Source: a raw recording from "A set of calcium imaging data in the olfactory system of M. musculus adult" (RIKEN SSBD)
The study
In vivo two-photon GCaMP imaging of the adult mouse olfactory system, from sensory neurons to mitral/tufted (M/T) cells, comparing activity during nasal airflow (natural, artificial sniffs or continuous) and during odors.

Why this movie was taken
It is one of a series with two odors (benzaldehyde, valeraldehyde) under continuous or periodic airflow, not chosen for what it shows. Here the labels suggest benzaldehyde 1:100 with continuous airflow in place of sniff pulses; the odor itself may be pulsed. Another trial has the same caption. Signal is inferred to come from M/T dendrites in glomeruli; GCaMP variant and genotype are not recorded. Both panels show the same 509 x 24 µm strip, 0.66 µm per pixel. Top: fluorescence, gray, lightly smoothed. Bottom: dF/F against the mean of 47-52 s, 4 µm blur: black no change, red +30%, yellow +80%, white +150% or more, blue -25%, cyan -50%. 207 frames, 0.106 s apart, each the mean of 3 scans, cover 47.0-68.8 s of a 76 s recording. Odor onset is not recorded; about 54 s is inferred from the series. No motion or bleaching correction; detector offset not subtracted.

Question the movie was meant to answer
Does fluorescence along the strip change around odor delivery under continuous airflow, and if so where, when and in which direction?

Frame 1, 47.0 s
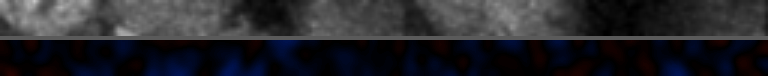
The strip crosses the glomerular layer of the olfactory bulb, where sensory axons meet the mitral and tufted (M/T) cells that carry odor information to cortex. GCaMP, probably in M/T dendritic tufts, sets the contrast: four or five brighter patches, roughly glomerulus-sized, look like separate tufts of neuropil, and the darker gaps are probably periglomerular cell bodies, vessels or unlabelled tissue.

From other work, each glomerulus collects axons from sensory neurons expressing one odorant receptor. Their glutamate depolarizes the tufts and calcium enters, while periglomerular and short-axon cells restrain the response and spread inhibition between glomeruli. An odor can therefore excite some glomeruli and suppress others. Sensory neurons also respond to airflow itself, so sniffing normally imposes a rhythm on this input. Steady flow should remove that rhythm, and the test is what benzaldehyde does to M/T calcium without it.

The tufts now appear to be at rest in ongoing airflow, well before the inferred odor onset near 54 s. Calcium departs from baseline only in faint, scattered increases and decreases that respect no glomerular border, as expected of noise. Because this frame falls inside the reference window, near-zero change does not mean silence: M/T cells may be firing tonically, giving inhibition something to reduce.

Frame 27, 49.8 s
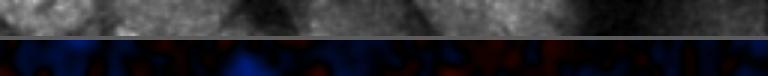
The M/T tufts stay at rest under ongoing airflow: no glomerulus moves to a new calcium level over these 2.8 s, and the resting fluorescence keeps the same pattern.

The small fluctuations are not all fine-grained, which qualifies my earlier description of them as respecting no glomerular border. The middle tuft dips weakly around 48.0 s, rises at 48.4 and again at 49.3 s, and is back near baseline by 49.8 s. Tufts that share one receptor's input, and are coupled by dendritic glutamate and gap junctions in other work, could fluctuate together like this, so weak spontaneous firing is possible. However, the dip extends through the neighbouring tuft and the dim tissue beyond it, and the 48.4 s rise spills into the adjacent gap. Slight brain movement or a shared signal fluctuation could therefore explain them as well.

None of these changes lasts, so they set the background that an odor response must exceed.

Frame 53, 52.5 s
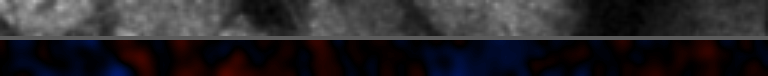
The M/T tufts remain at rest, with no glomerulus holding a new calcium level. The last moments, at 52.1 and 52.5 s, fall outside the reference window, so their near-zero change is no longer partly built in: resting calcium appears stable under steady airflow, with no obvious drift or bleaching so far.

The tufts fluctuate weakly and out of step. The middle tuft dips at 50.2 s and recovers by 50.7 s; the tuft at the far left rises slightly at 51.6-52.1 s, then falls back by 52.5 s. Weak spontaneous firing could do this, but so could noise.

Tissue movement explains one spot better. At the border between the second tuft and the dark gap, the signal flips from decrease to increase and back between 49.8 and 50.7 s, while a small bright structure enters and leaves the strip's edge. Pulse or breathing probably shifts the tissue there, so a later change confined to this border would be weak evidence of an odor response.

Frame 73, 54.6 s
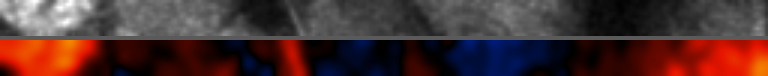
The odor response has probably begun: two separated groups of M/T tufts load with calcium while the glomeruli between them stay near rest. The far-left tuft is still at baseline at 54.3 s, but by 54.6 s it is up roughly 40-60% across its whole width, stopping at its border. The dim tuft at the far right rises by about 30-50% in the same third of a second. Tissue shift is unlikely, because the left tuft brightens within an unchanged outline while its neighbour barely changes.

This pattern fits benzaldehyde activating only some receptors, whose axons drive their own glomeruli. The timing suits the inferred onset, though true latency cannot be measured. Steady airflow evidently does not prevent a fast, strong response.

A thin process beside the dark gap also brightens, probably a dendrite of a responding cell, although it was faintly visible before and movement may contribute. The wide fourth tuft dips weakly, no more clearly than at 52.5 or 53.2 s, so inhibition is not yet shown.

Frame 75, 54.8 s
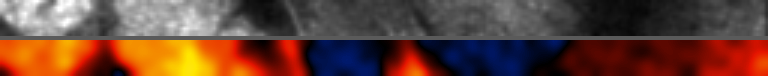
A second M/T tuft now joins the odor response about 0.2 s after the far-left one. Next to it, the second tuft goes from near rest at 54.6 s to about +15% at 54.7 s and +60% at 54.8 s, brightening across its width without moving. The far-left tuft gains a little more, reaching +50%, while the far-right one slips back from about +30% to +20%, so the glomeruli differ in timing as well as strength. The late tuft's receptor may need more benzaldehyde, or early local inhibition may have delayed its M/T cells; spread from the left tuft is less likely, since the gap between them stays near baseline.

The third and fourth tufts read about 5% below baseline, but this is little evidence of lateral inhibition yet. The fourth was already that low from about 54.0 s, before any tuft rose, and the third has dipped as far at rest.

The cleft between them and the bright structure at the second tuft's border also load. The border flickered before the odor, but its rise of nearly 40% is several times larger and recurs in the repeat benzaldehyde trial, so odor-driven neuropil is a better explanation than chance movement.

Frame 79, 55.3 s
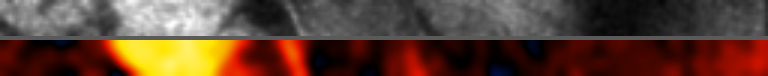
The two left-hand M/T tufts now diverge: the first loses its calcium while the second is still strongly loaded. The far-left tuft falls steadily from +50% at 54.8 s to near baseline by 55.3 s, within an unchanged outline. The second overshoots to about +115% at 55.0 s, then eases to about +90%.

A drop this quick, given GCaMP's own decay, suggests that firing in the first tuft stopped abruptly. Its sensory drive may have ended, as it would if the odor arrives in brief pulses, or periglomerular and granule cell feedback may have cut it short; the timing alone cannot separate them.

The third tuft makes its first small rise while the far-left one falls, to about +15% at 55.0 s, and is nearly back at baseline by 55.3 s. The fourth briefly reaches about +5%. Both are probably weakly and late excited, and the repeat trial shows the third tuft's rise at the same moment.

The thin process climbs to about +45% with the second tuft, which supports a responding dendrite. The far-right tuft sinks to about +5%, then regains +15% by 55.3 s, ahead of its neighbours.

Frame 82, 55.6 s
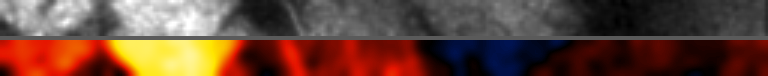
The far-left M/T tuft fires a second burst. From near baseline at 55.3 s it climbs to about +20% at 55.4 s and +45% at 55.5 s, then eases slightly, all within an unchanged outline. The two peaks are about 0.6 s apart. Breathing is an unlikely pacemaker, because the same steady airflow produced no such swings before the odor; odor arriving in pulses fits better, and 0.6 s is the artificial sniff period used elsewhere in this series. Alternating excitation and feedback inhibition remains possible, since two bursts do not establish a rhythm.

The second tuft follows: it sinks to +75% at 55.4 s and regains about +105% at 55.6 s, so pulses of excitation ride on a raised level that slow calcium or GCaMP decay may help to hold.

The third and fourth tufts dip by only a few percent at 55.4-55.5 s, too little to show inhibition. At 55.6 s they part: the third jumps to about +17%, trailing the far-left burst as its first rise did, which suggests delayed excitation, while the fourth stays low. The far-right tuft, which peaked first, fades toward baseline.

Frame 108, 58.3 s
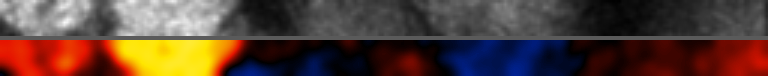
The odor response is now a regular rhythm, with glomeruli firing at different phases of a shared cycle of about 0.6 s. The far-left M/T tuft bursts at 56.1, 56.6, 57.3 and 57.8 s, reaching +46-50% and falling to about +10-15% between bursts. The far-right tuft peaks weakly about 0.1 s earlier, and the third about 0.2 s later, at +22-25% from troughs at or just below baseline. The second tuft rides the same cycle on a raised level, first swinging between about +60 and +100%, then less deeply as its troughs rise.

Fixed delays in a common cycle suggest pulsed input reaching glomeruli with different latencies. In other work M/T cells respond to one inhalation with delays and durations that sensory input alone does not explain (PMC6597857).

The fourth tuft rises briefly to about +6% at 55.8 s, then stays below baseline, dipping to about -10% with each outer burst. Lateral inhibition or reduced excitatory drive could do this; slow drift cannot explain the cycle.

The thin process fades from +20% at 55.7 s to about +5% by 56.6 s while the tufts keep firing. Its transient recurs in the repeat benzaldehyde trial but not with valeraldehyde, so it is probably an odor-specific, rapidly adapting response.

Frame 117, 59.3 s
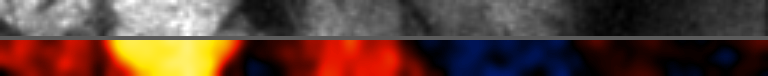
The rhythmic M/T response continues unchanged, with glomeruli active at fixed phases. The far-left tuft peaks near +47% at 58.4 s, drops to about +12% by 58.8 s and returns to +45% at 59.1 s; the far-right tuft runs the same course weakly, about 0.1 s ahead. The third tuft fires as they fade: from just below baseline at 58.4 s it jumps to about +34% at 58.6 s, is back at baseline by 59.0 s, and jumps again at 59.2 s. Its bursts are about 0.6 s apart and now stronger than at first.

Steady airflow therefore carries a strong odor rhythm. Breathing would be expected to modulate the resting tufts too, yet they showed no such cycle before the odor, so pulses of odor are the likelier pacemaker. The third tuft's lag could reflect slower excitation or rebound from inhibition.

The second tuft shares the rhythm, though its high level hides it: it swings between about +80 and +97%, peaking with the third. The fourth moves the other way from the outer tufts, reaching about -12% as they peak and -6% as they fade, consistent with phasic inhibition or phasic loss of drive on top of a sustained decrease.

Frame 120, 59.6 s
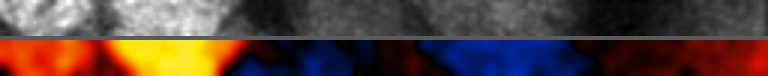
The alternation between glomeruli completes another cycle: the third M/T tuft switches off as the outer tufts reload with calcium. The third falls from about +27% at 59.3 s to less than half that a frame later, nears baseline by 59.5 s and dips slightly below it at 59.6 s. The far-left tuft bottoms near +10% at 59.4 s, then climbs to about +40%, while the far-right tuft rises to about +15%, slightly earlier and most strongly at its outer end. Their renewed agreement supports shared, paced input, and the far-left rise comes 0.5-0.6 s after its 59.1 s peak, keeping the rhythm.

The third tuft's loss of signal within 0.2 s is fast for GCaMP, so its firing probably stopped sharply, either because its own drive ended or because inhibition arrived.

The second tuft falls in step with the third, from about +95% to +80%, so even this strongly loaded glomerulus receives pulsed drive. The fourth deepens to about -12% as the outer tufts rise. This fits lateral inhibition waxing with their bursts, or a dip in its own excitatory input, on top of its sustained suppression.

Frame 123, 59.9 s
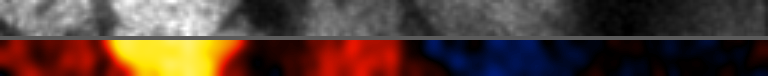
The third M/T tuft fires again as the outer tufts unload, in the same order as in every earlier cycle. From just below baseline at 59.6 s it rises to about +10% at 59.7 s and +33% at 59.8 s, filling its width, then eases to about +20%. Its last bursts peak near 58.6, 59.3 and 59.8 s, 0.5-0.65 s apart, so the pacing is regular within the frame interval.

The order is informative: the third begins rising while the far-left tuft is still near +40%, before that tuft drops to about +13% and the far-right returns to baseline. This leans toward delayed excitation of the third rather than rebound once its neighbours stop, but slow GCaMP decay could hide an earlier end to their firing.

The second tuft rises alongside the third, from about +80% to +93%, so two neighbouring glomeruli share the late phase. The fourth relaxes from about -12% to -5% without rebounding, consistent with inhibition, or loss of drive, that eases between outer-tuft bursts. A common focus shift hardly explains changes of such different size and phase.

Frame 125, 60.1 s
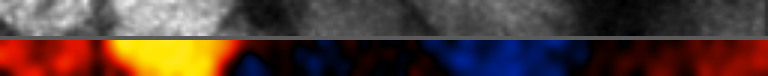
The third M/T tuft falls silent as the outer tufts begin another burst, so the alternation holds for a further cycle. The third drops from about +33% at 59.8 s to +8% at 60.0 s and reaches baseline by 60.1 s. Most of that fall comes while the far-left tuft is at its trough, near +8%; only then does the far-left climb to about +22%, roughly half a second after its last rise. Inhibition from the far-left burst therefore probably does not end the third's firing; loss of its own paced input or local feedback fits better. The far-right tuft rises one frame before the far-left, as in earlier cycles, so inhibition from elsewhere remains possible.

The fall is fast for GCaMP, which implies that firing stopped sharply.

The second tuft loses calcium on the same schedule, from about +90% to +73%, so its plateau is still being refilled by separate pulses of excitation. The fourth deepens slightly, to about -9%, again with the outer burst.

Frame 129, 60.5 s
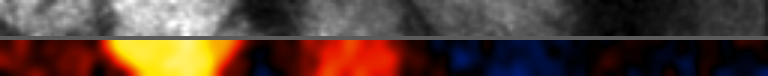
The third M/T tuft fires its tenth burst since the odor response began, again starting while the far-left tuft is still loaded with calcium. It dips slightly at 60.2 s as the far-left exceeds +40%, jumps to about +17% at 60.3 s with the far-left barely lower, and reaches +35% at 60.4 s. Only then does the far-left fall steeply, to about +10% by 60.5 s. Delayed excitation therefore still fits better than rebound from far-left inhibition. The far-right tuft was already fading by 60.2 s, however, so release by unseen glomeruli on its phase is not excluded.

The bursts come about 0.6 s apart, or 1.7 per second. That is slower than the 2-4 Hz reported for anesthetized rodents (PMC7378796), matches the artificial sniff period of the periodic trials in this series, and was absent at rest, so pulsed odor is the likeliest pacemaker, although its delivery is not recorded.

The second tuft refills with the third, from +73% to +95%. The fourth again relaxes, from about -12% to -4%, as the outer burst ends.

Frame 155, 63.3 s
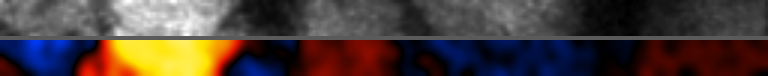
The rhythm stops after about 60.4 s and each glomerulus relaxes in its own way, which suggests that the odor pulses have ended; the repeat trial stops at almost the same moment. The far-left M/T tuft falls through baseline near 60.8 s and averages about -13% from 61.5 to 62.5 s, near -20% in its core, before starting to recover. GCaMP decay alone cannot produce an undershoot, so ongoing firing there is probably reduced. In other work, M/T suppression nearly always accompanies reduced glutamate release (PMC8059884), so weaker sensory drive is at least as likely as lateral inhibition.

The third tuft behaves differently: its last burst is not cut short but holds above +30% until 60.7 s, then decays from about +20% to +11% over more than two seconds. The next cycle, which would have silenced it, never comes, or it gives a weak response to odor offset.

The second tuft stops swinging and stays near +90%, so its excitation outlasts the pulses. The fourth stays near -8%.

A tissue shift of about 1 µm and a change in the far-left tuft's texture may distort the size of its decrease. However, the decrease follows excitation of this tuft in all three benzaldehyde trials compared and is absent in three valeraldehyde trials, so it is probably real.

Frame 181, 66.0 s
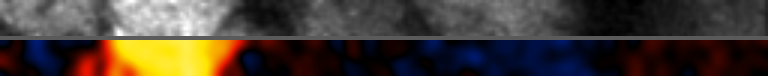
The M/T network relaxes toward rest except in two glomeruli. The far-left tuft stays near -9% until about 64.5 s, then recovers to about -2% by 66.0 s. The third tuft loses the rest of its slow afterglow, from about +11% to nearly baseline. The far-right remains only weakly raised, and no bursts return. The fourth shows no recovery beyond its usual fluctuation, holding near -8%, slightly deeper around 64.7 s and about -5% at 66.0 s.

The second tuft still holds near +85%, more than five seconds after the rhythm stopped, having lost only a few percent. GCaMP decay alone could not hold so flat a plateau, so its cells probably still fire, driven by residual odor, by sensory neurons whose response outlasts it, or by persistent local excitation. If this tuft's activity suppressed the far-left one, that suppression should not lift while it stays so active; recovery of the far-left tuft's own sensory drive, or adaptation of inhibition, fits better.

The second tuft's left flank remains raised and its right flank mostly lowered as the far-left recovers, so reversal of a tissue shift is an unlikely main cause, though a small focus change could contribute.

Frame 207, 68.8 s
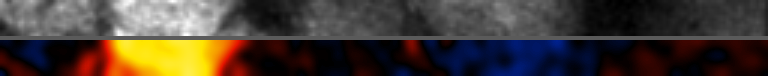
The network ends without returning fully to rest: the second M/T tuft stays excited, easing only from about +85% to +80%, while the fourth remains suppressed near -10%. The fourth has held between about -7 and -11% with no sustained recovery, whereas the far-left tuft is near baseline on average, with a weakly lowered core and a raised border. The two tufts therefore probably lose signal through different inputs. Inhibition sustained by the second tuft's activity, or a lasting fall in its own drive, could hold the fourth down; slow focus drift or bleaching is not excluded, although the repeat trial shows a similar decrease.

The third tuft wavers between slightly below baseline at 67.4 s and about +8% at 67.8 s. This is far weaker than its odor bursts and no evidence that the rhythm has returned.

Benzaldehyde under steady airflow thus probably evoked sustained excitation in one glomerulus, paced bursts at different phases in others, and a weak decrease in a fourth. The end of the bursts probably marks odor offset, and the second tuft's activity outlasts it by some eight seconds.

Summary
In the olfactory bulb, each glomerulus gathers axons from sensory neurons sharing one receptor, and local interneurons shape how its mitral/tufted (M/T) cells respond. GCaMP, probably in M/T dendrites, reports this activity.

From 47.0 to 54.5 s the tufts rested, with only weak, brief fluctuations and no rhythm. By 54.6 s calcium rose in the far-left and far-right tufts, and by 54.8 s in the second. Ten cycles followed, about 0.6 s apart, until 60.4 s. In each, the far-right tuft led the far-left by about 0.1 s and the third trailed it by about 0.2 s. The second overshot to +115%, then swung with the third on a plateau of about +80-95%. The fourth, after brief small rises, stayed about 5-12% below baseline, lowest when the outer tufts peaked.

When the bursts ended, the far-left tuft undershot to about -13% on average (near -20% in its core) and recovered by about 66 s. The third decayed slowly to baseline. The second remained near +80% and the fourth near -10% at 68.8 s, so the network never fully returned to rest.

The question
Yes, fluorescence changes, but the movie answers only partly. Increases begin at 54.6 s at both ends of the strip and reach the second tuft by 54.8 s; the third rises weakly from 55.0 s and clearly from 55.6 s, in bursts (33% at 59.8 s, baseline at 60.1 s). The fourth shows a modest decrease from about 56 s, and the far-left reverses to a decrease from about 60.8 s. Where, when and in which direction are clear for the increases. The decreases are smaller and focus drift may alter their size, but both recur in a second trial with the same caption. Timing relative to odor is unresolved because onset and offset are unrecorded. Valeraldehyde trials of the same strip give a different glomerular pattern, which argues for odor identity rather than airflow alone, but there is no airflow-only control.

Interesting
1. The tufts fire at fixed, different phases of a 0.6 s cycle despite steady airflow. Pulsed odor is the likeliest pacemaker: the rhythm is absent before the first burst and after the last, has the same period as the artificial sniffs of the periodic trials, and repeats with the same delays in a second trial. In those periodic trials airflow alone modulates the resting tufts. I am confident of the phases, less so of why they differ. Recording odor concentration and respiration while varying the pulse rate would test the pacemaker; imaging sensory axons with M/T dendrites would show whether the delays arise before the bulb.

2. The far-left tuft falls below baseline when the bursts stop, while the second stays excited. Its sensory input may be reduced, or its tonic firing inhibited; in other work M/T suppression nearly always came with reduced glutamate release (PMC8059884). The decrease recurs in three benzaldehyde trials but not in three valeraldehyde trials, in which this tuft is not excited. I am fairly confident that it is real, but not of its size. Imaging glutamate and calcium together, with and without local GABA-receptor block, would separate the causes.

3. The second tuft holds its plateau for some eight seconds after the bursts end, losing only about 15 percentage points, and does so again in the repeat trial. Odor retained in mucus, long-lasting sensory neuron responses or persistent local excitation could sustain it. The plateau is clear; its mechanism is unknown. Timed offset with a vapour sensor, longer recording and simultaneous imaging of sensory axons would show whether input outlasts the odor.

